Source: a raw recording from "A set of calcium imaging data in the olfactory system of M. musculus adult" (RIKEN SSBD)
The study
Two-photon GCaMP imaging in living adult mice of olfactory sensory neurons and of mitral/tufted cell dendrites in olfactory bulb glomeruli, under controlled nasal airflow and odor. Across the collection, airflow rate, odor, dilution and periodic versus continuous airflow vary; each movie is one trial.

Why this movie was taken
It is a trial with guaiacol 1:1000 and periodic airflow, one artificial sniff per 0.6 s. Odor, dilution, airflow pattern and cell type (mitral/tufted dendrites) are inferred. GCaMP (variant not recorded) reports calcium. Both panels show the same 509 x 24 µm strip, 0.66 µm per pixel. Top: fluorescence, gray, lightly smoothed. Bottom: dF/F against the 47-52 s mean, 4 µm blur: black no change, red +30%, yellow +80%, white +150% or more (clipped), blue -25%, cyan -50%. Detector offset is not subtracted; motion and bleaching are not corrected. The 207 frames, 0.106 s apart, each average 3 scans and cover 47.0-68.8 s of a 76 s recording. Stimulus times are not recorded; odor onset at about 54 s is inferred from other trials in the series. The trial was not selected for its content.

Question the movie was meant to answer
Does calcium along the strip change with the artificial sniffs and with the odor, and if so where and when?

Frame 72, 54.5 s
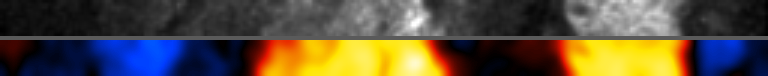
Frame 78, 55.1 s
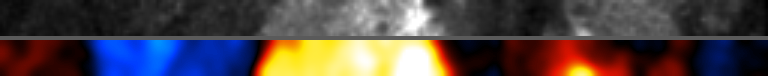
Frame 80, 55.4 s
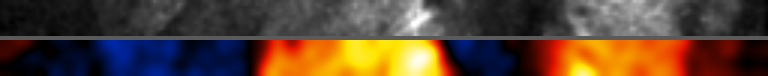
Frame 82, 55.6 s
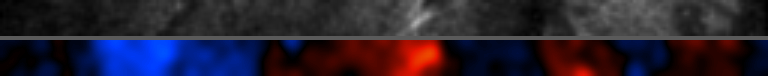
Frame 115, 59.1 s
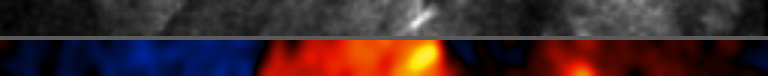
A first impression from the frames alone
A border process shares the onset phase of the middle tufts but the stop time of the far-end glomerulus. Seen: at 55.1 s and on later odor sniffs (56.3-60.0 s) this spot fills with the middle stretch while the glomerulus it borders is at or below its mean. It stays strong after the glomerulus has faded. At 60.7 s it fails together with that glomerulus, while the middle is still well above its mean. Notes 7-11 called it a separate tuft population, but the shared stop suggests shared sensory input. Inference: it may be a process of another cell class in the same glomerulus, for example an early-firing, weakly adapting tufted cell against late, adapting mitral tufts. If so, the late phase and fading of the glomerulus would arise partly after the sensory axons. Known: tufted cells tend to fire earlier in the sniff and are less suppressed than mitral cells. Alternative: it belongs to a third glomerulus that ends at the same odor threshold.

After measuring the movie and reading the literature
Border spot outlasts its fading neighbour glomerulus
In one trial, a tiny bright spot on the border of a smell-processing unit in a mouse's brain keeps responding strongly to each odor sniff, while from the second sniff on the unit itself fades and lags; whether the spot belongs to that unit or to a neighbour cannot be told.

What cannot be tested comes first. The strip does not show which glomerulus the spot enters, no label gives its cell type, and no second odor or movie was offered. The first reader's interpretation therefore stays open.

What is seen: a small bright spot on the inner border of the larger right-hand glomerulus, cut off by the lower strip edge. On 9 of 9 sniffs from the second to the tenth it rises before the glomerulus, which is then near or below its resting level. Its peak falls only from 3.4 to 2.5 dF/F over ten sniffs, while the glomerulus falls from 2.3 to 0.36. No core patch of the glomerulus resembles it (210 overlapping patches, about 20 independent areas).

Two corrections matter. On the first odor sniff the spot and glomerulus rise together, so the timing difference appears only as the glomerulus fades. And the spot trails the middle on 10 of 10 sniffs, by 25-71 ms, so it does not share the middle's phase exactly. The shared stop near 60.6 s is real but is one event, and 3 of 3 other glomerular regions change state at that sniff. It looks like the end of the odor, and says little about shared input.

Membership is inferred. A second structure outside the glomerulus follows the spot (r 0.95), with a separate signal maximum. This leans toward another unit at or below the strip edge (about 0.5). Against it, the spot's signal also reaches a few pixels inward, and raw early signal on the inner side is about as large as outside. A cell of the same glomerulus remains possible (about 0.33). Neither inhibition nor sensory adaptation was tested as the cause of fading.

Could processing produce it? Each frame averages 3 scans and the dF/F panel is blurred by 4 µm. The numbers come from the lightly smoothed gray panel with the display gamma undone. Averaging limits timing to 106 ms per frame, so single lags are uncertain and only their repetition counts. Blur and out-of-focus light can widen the spot and blend it with the glomerulus, but cannot make it rise while the glomerulus is low. The single plane and narrow excerpt are why its shape and membership are unknown. Saturation and motion are excluded.

The nearest paper opened, PMC6597857, shows sister tufted cells of one glomerulus differing in timing under artificial inhalation. PMC8059884 shows adapting responses that differ between glomeruli. What is left is one new example of known diversity. The record has no paper, and searches found none.

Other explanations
1. Distinct cell or process of the same glomerulus (for example tufted or external tufted), about 0.33. For: contact with the border, same first sniff, same last sniff; sister tufted cells of one glomerulus differ in timing (PMC6597857). Against: 0 patches in the glomerulus core behave like the spot; the shared stop is field-wide; no cell-type label. Paired mitral and superficial tufted onset latencies did not differ significantly in PMC6597857, so early timing does not name a tufted cell.

2. Part of the middle glomerulus, about 0.05. Against: the middle responds at 53% of its odor mean in the stop sniff, the spot not above pre-odor level; about 90 µm of weakly responding tissue lies between.

3. Same drive to both, with inhibition or adaptation acting only on the glomerular tufts from sniff 2, about 0.1 (a mechanism within rival 1). For: timing and amplitude part together from sniff 2. Different sensory adaptation would look the same.

4. Motion, clipping, blur or averaging artefact, under 0.02 for the spot itself.

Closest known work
Nearest: PMC6597857 (opened, passages). Sister superficial tufted cells and glomerular neuropil under artificial inhalation differ in latency and duration. Same: diversity among elements of one glomerulus. Differs: inhalation at 0.25 Hz with, in most cases, minimal adaptation from one inhalation to the next. Left as new: one border spot that stays strong over ten 0.6 s sniffs while the adjoining glomerulus fades and lags; its membership is unknown.

PMC8059884 (opened, passages): glutamate input to mitral/tufted dendrites adapts, facilitates or suppresses over repeated inhalations, differing between glomeruli. Supports different input as an explanation.

PMC8474650 (opened, passages): bulb output adapts over repeated presentations while input stays stable; output is heterogeneous. Differs: whole glomeruli, repeated presentations.

PMC5890244 (opened, passages): sister M72 mitral/tufted cells respond diversely to most ligands. Differs: spikes, awake, first sniff.

PMC3578271 (opened, passages): responsive juxtaglomerular neurons cluster near the glomerulus with the same odor response. Relevant to a border cell.

PMC10957668 (opened, passages): review; mitral and tufted cells fire at different respiratory phases.

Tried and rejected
Airflow phase before odor as a fingerprint of origin: the spot's lag moves from 158 to 62 ms with the assumed share of glomerular light, so it decides nothing. Scattered glomerular light as the spot's source: rejected, since the spot rises with the glomerulus near or below its mean on 9 of 9 sniffs. A purely outward spread, which I stated in my first report: not upheld. Full regression map of a check: circular at the spot pixels, so only pixels away from it are used. Motion: rejected. A check failed on a syntax error and was rerun as a check.

